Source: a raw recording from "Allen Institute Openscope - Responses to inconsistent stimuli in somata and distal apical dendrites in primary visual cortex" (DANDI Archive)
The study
Mice were habituated to visual sequences with consistent features. Inconsistent events were then introduced over several sessions during two-photon imaging of cell bodies or distal apical dendrites of layer 2/3 or layer 5 pyramidal neurons in primary visual cortex, to ask how the two compartments respond and whether this changes with experience.

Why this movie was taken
It is one excerpt from that collection, not chosen for its content, and may be uneventful. An awake, head-fixed female mouse (Cux2-CreERT2;Camk2a-tTA;Ai93, 90 days old) is on a running disc. The single panel shows layer 2/3 pyramidal cell bodies, 175 µm deep, with GCaMP6f (brighter when calcium rises with activity). Squares flow leftward (temporal to nasal) at 50 degrees/s throughout; from 18.8 to 22.8 s, 25% of them reverse direction. Running is intermittent, with 2 s means of 0 to 8 cm/s and about 0 from 24 to 34 s; mean pupil diameter is 0.71 to 0.82 mm. The 160 frames span 0 to 47.58 s, about 0.3 s apart, each averaging 9 raw frames, so faster changes are blurred. Pixels are 0.781 µm. The stack is motion-corrected, cropped and lightly smoothed, with fixed contrast (gamma 0.8); the picture may be rotated or mirrored.

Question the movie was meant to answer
Does fluorescence of individual cells change during the clip, and does any change relate to the inconsistent flow or to running?

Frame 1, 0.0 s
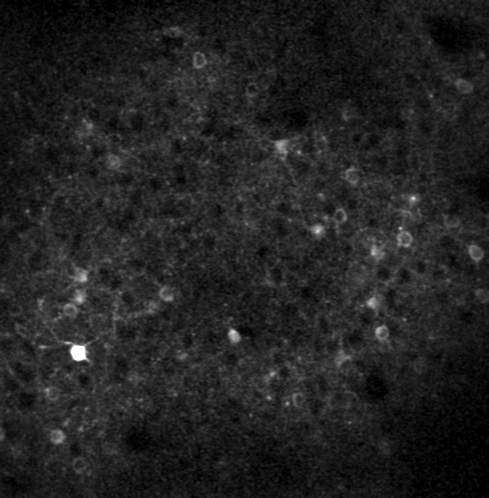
Layer 2/3 pyramidal neurons of mouse visual cortex combine feedforward visual input on their basal and proximal dendrites with feedback on their apical tufts, while local inhibition keeps firing sparse. Spikes open voltage-gated calcium channels, and GCaMP6f reports the calcium that enters, rising quickly and decaying over several hundred milliseconds, so each frame shows recent firing rather than single spikes. The experiment will reverse a quarter of the flowing squares from 18.8 to 22.8 s, asking whether cells signal the violated flow; running, which is known to raise gain in this area, is a competing drive.

At present, with consistent flow, most labelled cells look quiet: they appear as dim rings, because GCaMP stays in the cytoplasm and out of the nucleus. Small dark discs are probably unlabelled somata, and larger dark gaps are probably vessels, set in a faint neuropil of dendrites and axons. One neuron far outshines the rest, with its soma saturated and proximal dendrites visible; a second, rounder cell is moderately bright and filled. Either could be firing strongly, or could hold excess indicator that has entered the nucleus, as happens in overexpressing cells. One frame cannot separate these: a transient would fade, whereas overfilling would persist.

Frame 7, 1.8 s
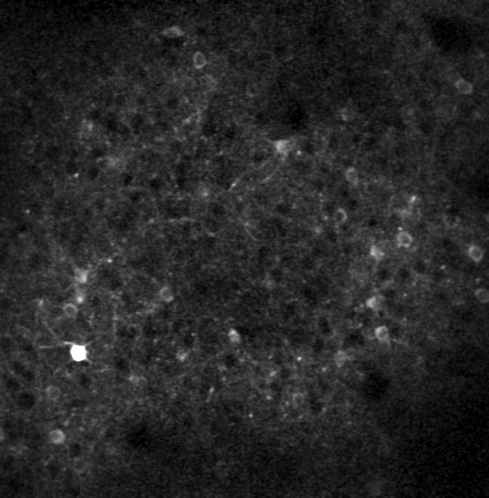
Individual layer 2/3 neurons are firing briefly and at different times under consistent flow, as expected of sparse coding. A neuron at the edge of the field, barely visible at first, flares at 0.6 s with a dendrite lit, then dims to near baseline by about 1.5 s. Another, at the opposite margin from the saturated cell, peaks near 1.2 s and fades just as fast. Such rise and decay fits a short spike burst, with calcium then pumped out and GCaMP6f releasing it. No violation has occurred, so these are baseline activity or responses to the ordinary flow.

The rounder bright cell from the first note has dimmed, favouring a decaying transient over overfilling alone. The saturated soma stays clipped, but its dendrites fade near 1.5 s and return, suggesting that its calcium does vary. Thin processes also brighten from 1.5 s near an upper-central soma that barely changes; they may belong to an active out-of-plane neuron, though slight axial motion could contribute.

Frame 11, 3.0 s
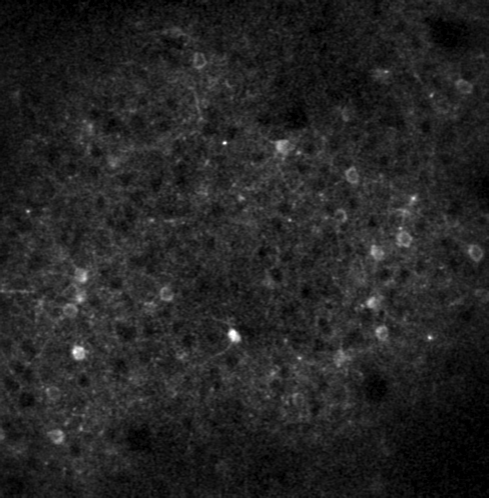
The neuron that had been saturated is now coming down, so most of its brightness was calcium from strong firing rather than overfilling. Its dendrites fade by 2.4 s, while the soma stays clipped until then and looks patchy by 2.7 s. Thin dendrites typically clear calcium faster because they have more membrane per volume, and clipping hid the start of the somatic decline. The soma still outshines the resting rings, from residual calcium or higher indicator content.

Activity has meanwhile passed to other cells. One neuron right of centre flares at 2.1 to 2.4 s with a process lit, then falls back toward a ring by 2.7 s. Another, below centre, jumps at 2.4 s with two dendrites filled, probably by backpropagating spikes; they fade by 3.0 s while its soma remains bright. The surrounding cells stay nearly steady, so these are separate bursts under consistent flow, not a field-wide gain change such as running might produce.

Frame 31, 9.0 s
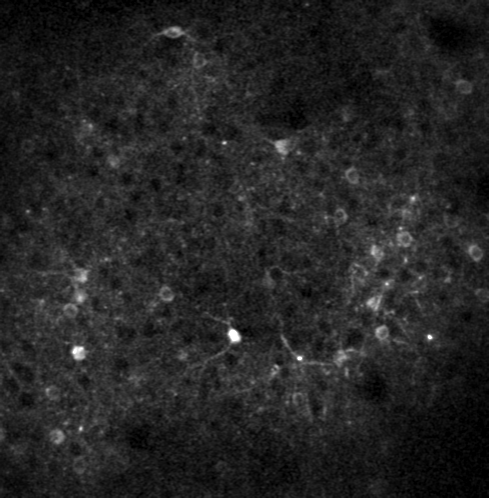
Two layer 2/3 neurons fire in repeated bursts, sometimes apart and sometimes together, although the consistent flow has not changed. The formerly saturated neuron falls close to its neighbours' level by 3.9 s, so its leftover brightness at 3.0 s was mostly residual calcium. It flares with several dendrites lit at 4.8 s, declines, saturates again by 7.2 s with dendrites relit, and brightens a third time by 8.4 s. The neuron below centre is dim from 3.9 to 5.4 s, then fires at 6.0, 7.2 and 8.7 s, each time filling its dendrites. The two coincide at 7.2 s but not at 4.8 or 6.0 s, so their drives are at most partly shared, perhaps because squares cross different receptive fields.

At 9.0 s more cells are active together: a neuron at the upper margin lights with two processes, and dendrites brighten on the lower right, some running through a bright spot that may be a branch point of an out-of-plane cell. Resting rings stay steady, arguing against axial motion. Shared visual input, running or chance could explain this coincidence, but not the violation, still ten seconds away.

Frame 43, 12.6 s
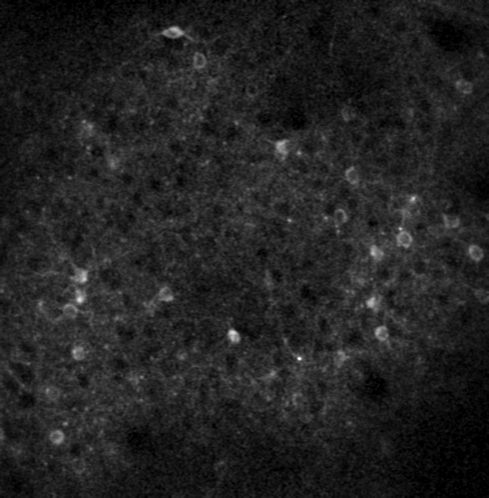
The coincident activity at 9.0 s breaks up quickly, and the neurons go back to bursting on separate schedules under the same consistent flow. The lower-right dendrites have largely faded by 9.6 s. The neuron below centre dims by 10.2 s, then fires again by 10.8 s with its dendrites refilled. Its processes fade by 11.4 s while the soma stays bright and declines more gradually to 12.6 s, again fitting faster calcium clearance in thin dendrites.

The upper-margin neuron nearly disappears by 11.4 s, then fires twice, at 11.7 s and again by 12.6 s with its processes lit. The bright spot, lost by 10.2 s, is nearly absent for the first of these bursts and partly returns with a thin process at the second, supporting a neurite of an intermittently active cell. The two are therefore only loosely paired, and the below-centre neuron is falling at 12.6 s, so any shared drive is selective. Resting rings barely change, which argues against a large, uniform running-related gain increase. All this variability precedes the violation and sets the baseline for judging it.

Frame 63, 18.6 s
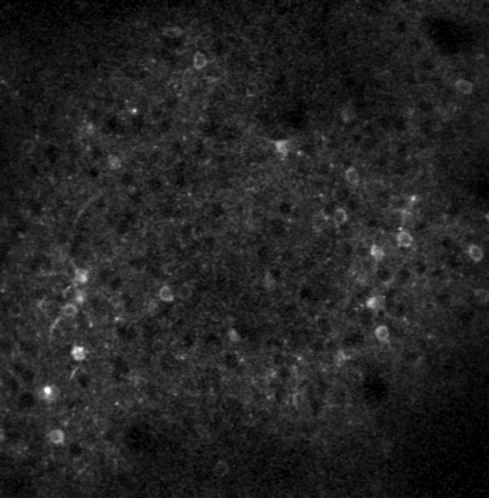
Layer 2/3 neurons keep bursting one after another under consistent flow. The below-centre neuron refills its dendrites by 13.5 s, stays bright to 14.4 s, dims, then fires a further burst at 16.8 s with dendrites lit; its soma sinks close to background by 18.6 s, as expected if firing stops and calcium is cleared. The lowest lower-left ring cell and a right-hand neuron flare briefly at 14.1 and 14.4 s. The upper-margin neuron is already a dim ring by 13.5 s, while the lower-right bright spot and its process flash at 13.5 and 15.6 s, confirming that their pairing is loose.

The strongest burst comes from the first-saturated lower-left neuron, which saturates by 17.4 s and has largely recovered by 18.6 s. Near it, a bright spot on a resting cell's rim, which also flashed between 6.6 and 8.1 s, lights at 15.6 and most strongly at 18.3 to 18.6 s, with a curved process. The ring beneath barely changes, so spot and process are probably neurites of one out-of-plane neuron.

Even this 18.6 s activity essentially precedes the violation, so it cannot be credited to reversed squares. Vigorous single-cell bursts therefore occur without it.

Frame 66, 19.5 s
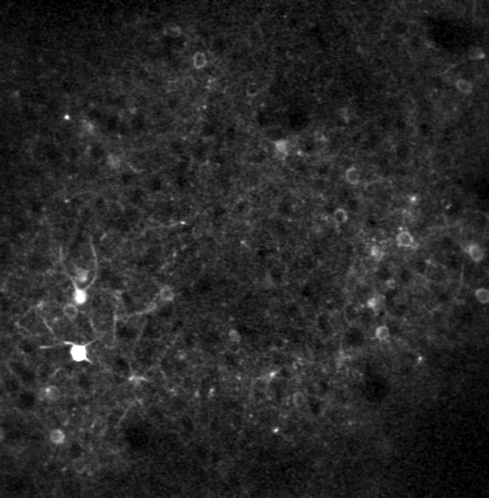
Many layer 2/3 neurons fire almost together shortly after the violation begins, the broadest coincidence so far. Through 18.9 and 19.2 s the field is nearly quiet; then, by 19.5 s, two neighbouring lower-left neurons jump from moderate brightness to saturation and light their proximal dendrites, as expected if strong spike bursts backpropagate. The branching neurite to their right brightens in step with the lower of the two, so it is probably one of its dendrites. A star-shaped cell, a spindle-shaped structure below centre, and cells at the right margin and upper right also begin to rise. The neuropil brightens by about a tenth in every part of the field, so many axons and dendrites beyond the labelled somata are probably recruited. Unlabelled somata keep their positions and contrast, which argues against axial motion.

The rise comes roughly 0.4 to 0.7 s after onset, late for a purely feedforward response even allowing for indicator rise and frame averaging. Reversed squares may have needed time to reach receptive fields, or recurrent or feedback input may have contributed. Running averages only 2 cm/s from 18 to 20 s, but its exact onset is unknown, and this is one trial. The curved process fades by 18.9 s before its bright spot does, as thin processes usually do, so the two can still belong to one neuron.

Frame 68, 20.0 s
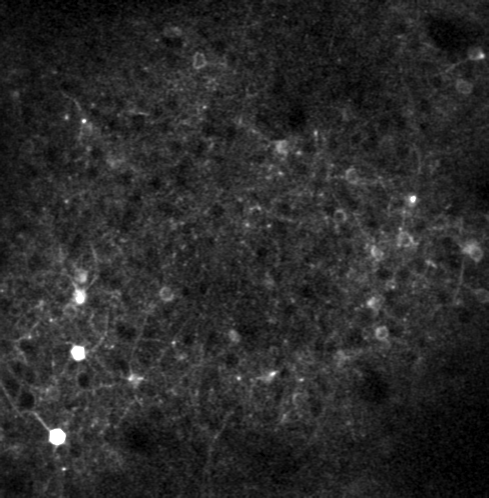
The response to the reversed flow reaches its peak, with firing recruited across the whole field about 1.2 s after onset. A third lower-left cell, a dim ring at 19.5 s, lights its cytoplasm and a long dendrite by 19.8 s and saturates by 20.0 s, its nucleus hidden by clipping. The two neurons that led the burst lose much of their dendritic signal while their somata stay bright, suggesting that their strongest firing has passed.

On the right, a compact bright cell or apical trunk flares with branching dendrites at 19.8 s; the branches fade by 20.0 s. The upper-right neuron and a spindle-shaped structure below centre also flare, and neither had done so in the preceding 19 s. The neuropil now glows about a sixth brighter than just before the reversal, in every quadrant, so many fine axons and dendrites are active at once. Most rings keep their contrast, and the unlabelled somata stay sharp, so a change of focus is an unlikely cause; rings that seem to fade are mostly outshone by lit neuropil.

Staggered onsets suggest inputs arriving at different times, perhaps as reversed squares cross separate receptive fields. Locomotion may contribute, although a faster run at 2 to 4 s brought no comparable rise.

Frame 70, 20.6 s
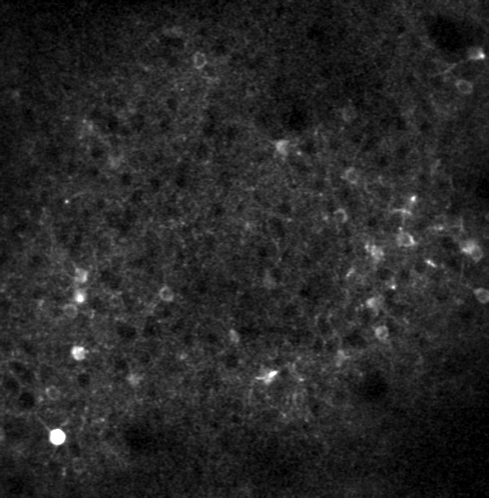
The field-wide burst is winding down although a quarter of the squares are still reversed, so these layer 2/3 neurons do not fire strongly throughout the violation. The two that led the burst have lost their dendritic signal; both somata are coming off saturation by 20.6 s, and the star-shaped cell beside them fades. The lowest neuron remains clipped, but its main dendrite dims after 20.3 s, suggesting that its firing has also slowed. Inhibition, adaptation or squares leaving the receptive fields could each end the firing.

Meanwhile a spindle-shaped cell or dendrite to the lower right of the below-centre neuron strengthens to 20.3 s and holds to 20.6 s, and cells at the right margin and upper right stay bright. The below-centre neuron, so active earlier, stays near its floor throughout. The violation therefore recruits some neurons and not others, which argues against a simple running-related gain common to all cells.

The neuropil is also dimming but still exceeds its level before the reversal. Short neurites newly bright on the right probably belong to further active cells, since the unlabelled somata show no change of focus.

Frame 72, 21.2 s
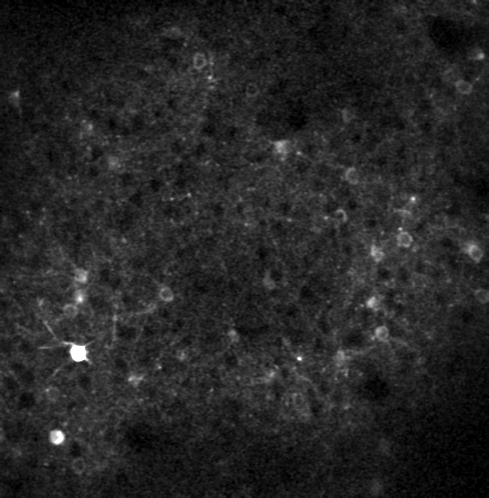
A lower-left neuron that helped lead the burst fires strongly a second time, so the decline at 20.6 s was a pause between its bursts rather than the end of its response. Its patchy soma saturates again by 20.9 s with only short processes lit, and by 21.2 s several longer dendrites are bright as well, probably from continued spiking that backpropagates into them. Another reversed or ordinary square crossing its receptive field could supply the renewed drive about 2 s into the violation; it also burst repeatedly before the reversal, so its own pattern of activity could suffice.

Its companions do not follow. The lowest neuron comes off saturation by 21.2 s as calcium clears, the upper-right cell dims and loses its process, and the spindle-shaped structure below centre drops sharply by 20.9 s and is near its earlier level by 21.2 s. The neuropil continues to dim with them. Refiring is thus private to one cell while the shared response decays, so uniform running-related gain again fits poorly. The bright spot on the lower right that flashed before the violation also returns, another intermittently active neurite.

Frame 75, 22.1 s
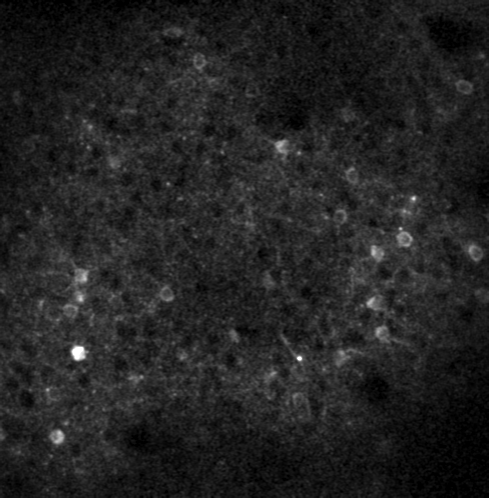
The second burst in the lower-left neuron is ending, and this part of layer 2/3 grows quieter although the reversed squares remain on screen. The neuron's long dendrites largely vanish by 21.5 s, leaving short stubs that are nearly gone by 21.8 s, while its soma stays clipped and only turns patchy by 22.1 s. As in its earlier burst, calcium clears first from the thin processes, so the bright soma now mostly reports past firing. The lowest neuron keeps dimming and its darker nucleus re-emerges, confirming that it was active rather than overfilled.

No other soma flares to replace them, and the neuropil is back at the level it had before the reversal, so about 3 s into the violation there is no sustained, field-wide response. Strong firing came in one early burst, far broader than any before it, plus one repeat. That fits a transient response to the change, ended by adaptation or inhibition, better than the scattered bursting seen earlier, though one trial cannot prove the link.

Below centre, the bright spot and process that flashed under consistent flow light again by 21.8 s and remain at 22.1 s, the same intermittently active neurite.

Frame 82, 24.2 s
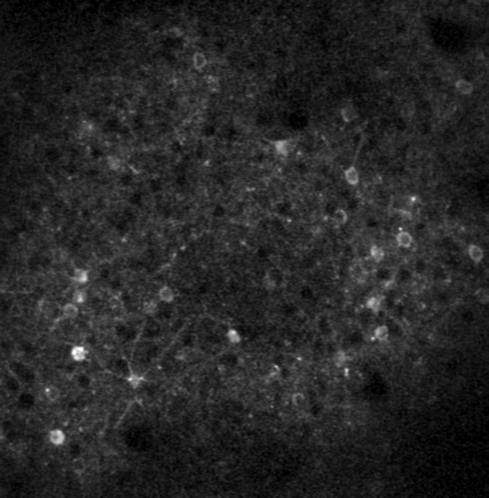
Layer 2/3 keeps firing in separate bursts around and after the end of the reversal at 22.8 s, so strong activity is not confined to the violation. The lower-left neuron that fired twice is fading as calcium clears, falling from saturation to a patchy soma by 22.7 s, with a small partial rebound at 24.2 s. The neuron below centre, silent since before the reversal, restarts just before it ends: it brightens at 22.7 s, dims by 23.0 s, and brightens again from 23.6 s with fine processes nearby. The lowest lower-left neuron rises again at 23.0 s, and a right-hand ring cell flares at 23.9 s.

The clearest new burst comes 1.4 s after consistent flow returns. A star-shaped lower-left neuron, which also took part in the violation burst, is barely visible at 23.9 s and lights several long dendrites together by 24.2 s, as expected of spikes backpropagating through the arbor. A right-hand neuron also brightens its soma and one process. The restored flow, the end of running around 24 s, or chance could explain this timing. Only a few cells are involved, and the neuropil brightens much less than at 20 s.

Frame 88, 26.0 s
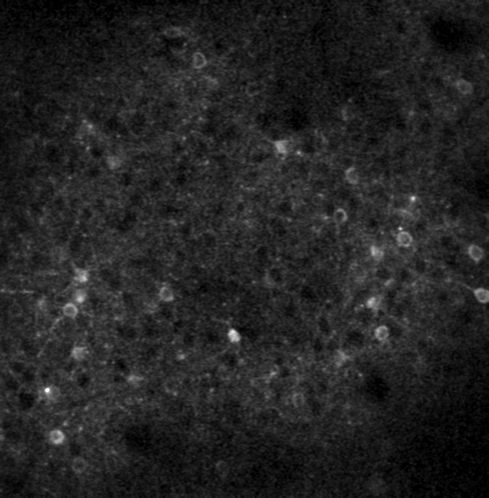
Layer 2/3 neurons fire in another lower-left cluster, now under restored consistent flow and with running near zero, so neither reversed squares nor ongoing running is needed for local coincidences. By 24.5 s a ring cell that had been resting and the lowest neuron both saturate with dendrites lit; the lowest and the star-shaped cell also fired during the violation. Yet this cluster is smaller. The filled lower-left cell, the upper-right neuron and the spindle-shaped structure, which flared together under reversed flow, all stay quiet, and the neuropil hardly brightens. It therefore shows that neighbours can fire together without reversal, but does not match the field-wide burst. A rebound to restored flow remains possible.

The lowest neuron decays from 24.8 s, while the ring cell stays bright to 25.1 s before falling, so it probably fired longer. Its nucleus stays darker than its cytoplasm even at peak, as expected of excluded indicator. The star-shaped neuron loses its dendrites by 24.8 s and relights them with its soma at 25.4 s, a second burst.

The below-centre neuron rises by 25.1 s and stays bright, and a right-margin neuron flares with its process at 26.0 s, so separate firing continues at rest.

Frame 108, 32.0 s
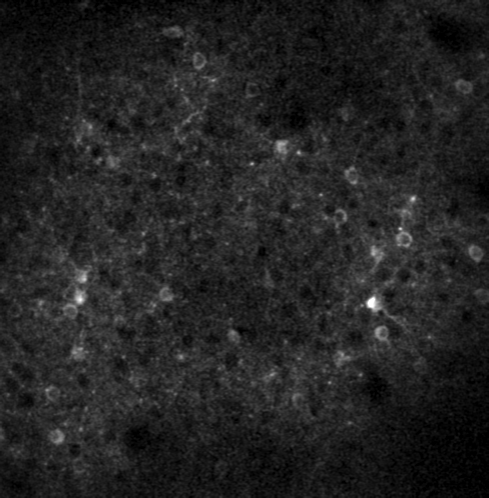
Layer 2/3 neurons still fire strong, brief bursts while the mouse is nearly stationary and the flow is consistent, so neither running nor reversed squares is required. The field first quiets: the below-centre and right-margin neurons lose most of their signal by 26.9 s, and few cells stand out at 28.1 s. The upper-margin neuron then lights its processes at 29.0 s, is dim at 29.9 s and flares more strongly at 31.1 s, showing two separate bursts.

At 31.1 s a right-hand neuron also saturates with several long dendrites filled, probably by backpropagating spikes; it lies beside the compact right-hand structure that flared under reversed flow but is a different cell. Both 31.1 s neurons have fallen near baseline by 32.0 s, consistent with calcium clearance after short bursts. The ring cell beside the right-hand neuron barely changes, so focus drift is an unlikely cause. By 32.0 s another right-hand soma saturates with a dendrite lit, and one lower-left cell brightens modestly.

Vigorous firing in single cells therefore needs no violation. These bursts involve two or three neurons at a time, however, and not the many somata and the glowing neuropil of the violation burst. Ordinary squares or ongoing network input could drive them.

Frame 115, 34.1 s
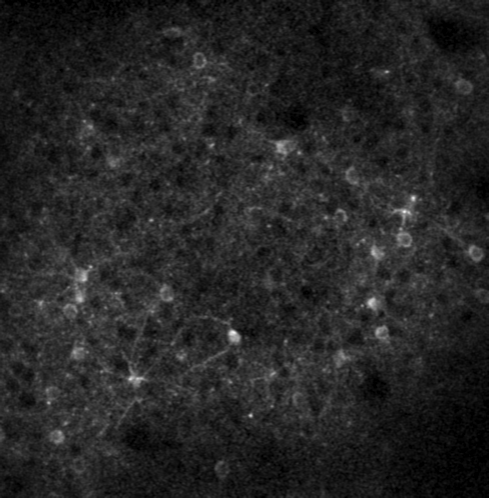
Layer 2/3 passes through a lull and then fires a new coincident burst as the stationary period ends. The right-hand neuron that saturated at 32.0 s fades by 32.6 s, fires again at 33.2 s with its dendrites relit, and declines once more. Almost nothing else changes until then, so this repeat looks like drive private to that cell.

By 34.1 s the below-centre neuron jumps from dim to bright with two long dendrites filled, consistent with backpropagating spikes. A star-shaped cell to its lower left, nearly invisible before, lights several radiating dendrites, and the right-hand neuron that saturated at 31.1 s lights again, more weakly, with the same dendrites. Running is near zero only until about 34 s, so arousal or movement onset could contribute, as could ordinary squares.

Unlabelled somata keep their position and contrast, and resting rings stay steady, so these rises are real firing and not a change of focus; fine neurites appearing from 33.8 s and a faint ring near the lower margin are probably further weakly active cells. The compact structure and upper-right cell that fired under reversed flow stay silent.

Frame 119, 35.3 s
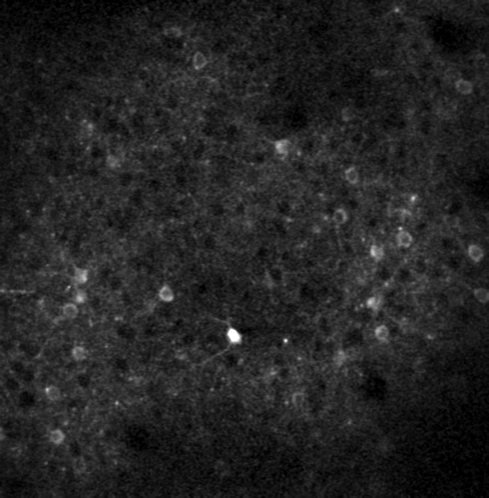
Two neighbouring layer 2/3 neurons fire overlapping bursts under consistent flow, just after the stationary period. The below-centre neuron's 34.1 s activity was only a weaker prelude: it dims and loses its dendrites by 34.4 s, then saturates at 34.7 s with both main dendrites strongly lit. The ring cell to its upper left starts earlier, brightening at 34.4 s, and peaks at 34.7 s with several processes filled, probably by backpropagating spikes. It has lost more than half of that rise by 35.0 s and is a dim ring again by about 35.6 s, its nucleus dimmer than its cytoplasm throughout. Its partner holds its dendritic signal to 35.0 s and stays clipped at 35.3 s, so it probably fired longer or harder.

The star-shaped cell fades over the same interval and the right-hand neuron is dim again by 34.7 s, so the earlier coincidence did not build into population-wide activity. Most other rings barely change, even though running has resumed at about 7 cm/s. Shared local or visual input could drive the pair. Resumed movement could contribute, but uniform gain would not pick out two cells.

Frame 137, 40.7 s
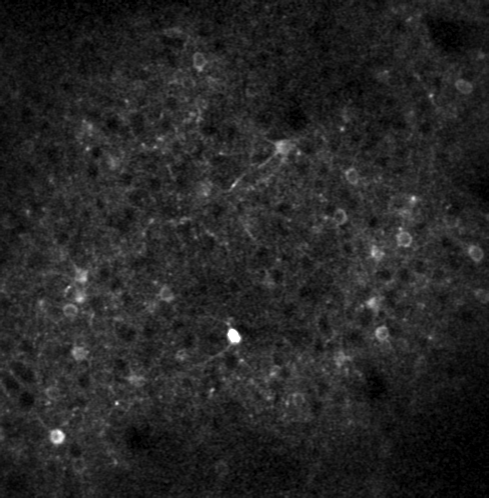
The below-centre neuron finishes one burst and then fires a longer one under consistent flow. It falls from clipped to dim by 36.2 s, rises slightly at 37.1 s, dims again, and saturates by 38.9 s with two long dendrites filled. The dendrites fade by 39.8 s, relight strongly at 40.4 s and fade again at 40.7 s, while the soma remains clipped throughout. Because the same soma cleared within about 0.9 s earlier, it kept spiking for almost 2 s, with at least two stronger volleys.

Other neurons fire at different times. The upper-central neuron saturates at 36.8 s with its own short processes lit and fades by 37.7 s; the upper-margin cell brightens only at 37.1 s. A far-left ring cell, hardly visible before, lights at 36.5 s. The lowest lower-left ring cell rises from 40.4 s and flares at 40.7 s, with a thin process lit.

At 40.7 s a long process reaching the upper-central soma lights, although that soma stays moderate. The same process stayed dark during the soma's own burst at 36.8 s, and it lights together with other neurites fanning out further toward the middle of the field, so it most likely belongs to another, out-of-plane neuron. Most rings stay steady, so uniform running-related gain remains unlikely.

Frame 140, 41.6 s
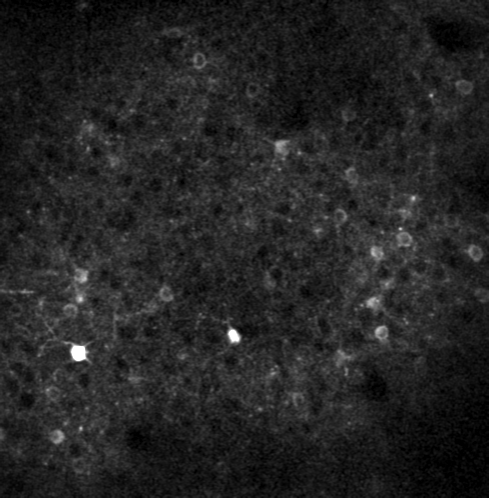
A lower-left layer 2/3 neuron starts a strong burst while the below-centre neuron sustains its own, both under consistent flow. The lower-left cell goes from dim to saturated within one frame, by 41.0 s, with several proximal dendrites lit, probably by backpropagating spikes. Its dendrites dim at 41.3 s and return at 41.6 s while the soma stays clipped. A branching process that reaches toward a neighbouring resting cell dims and returns with them, as it has in this neuron's earlier bursts, so it is probably one of its dendrites. Because thin dendrites follow firing more closely than the soma, the dip most likely marks a pause between two volleys.

The below-centre neuron's dendrites brighten slightly again at 41.0 and 41.3 s, supporting the idea that it kept spiking; they fade by 41.6 s, so firing has probably slowed. The lowest ring cell falls toward rest from 41.0 s, a short burst handed over rather than shared. The upper-central cell's long process disappears within 0.3 s while its soma hardly changes, as expected if the process belongs to a different neuron.

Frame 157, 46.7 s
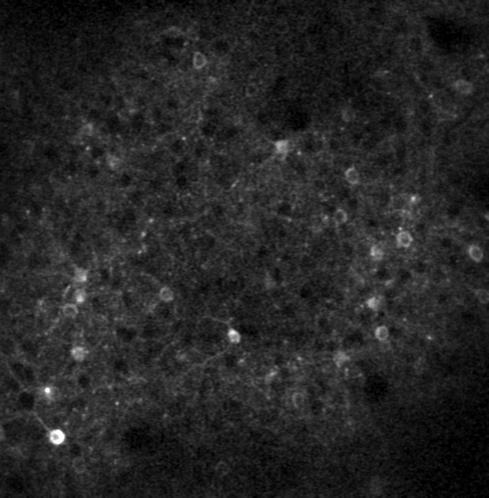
The lower-left layer 2/3 neuron ends one burst, fires a shorter one and then quiets, while other cells take over under consistent flow. Its dendrites, including the branching one near the neighbouring resting cell, fill most brightly at 42.2 s and fade by 43.4 s, so this was its strongest volley of the burst. The upper-right neurites and a right-margin cell are also bright around 42 s. Its soma is patchy by 44.3 s, saturates again at 44.9 s with only short processes lit, then dims to 46.7 s. The right-hand neuron of the 31.1 s burst lights its dendrites at 44.6 s.

The below-centre neuron is dim by 42.5 s, so its long burst had ended, and refires by 46.7 s with two dendrites lit. The lowest ring cell brightens strongly then too, its nucleus still darker than its rim, after another right-hand neuron flares at 44.0 and 45.8 s. A bright spot beside a lower-left ring persists from 44.9 s, the crossing neurite that was lit just before the violation.

These bursts occur in a few cells at a time, with running from 0 to 5 cm/s, so they show no clear link to running. None recreates the field-wide brightening that followed the reversal.

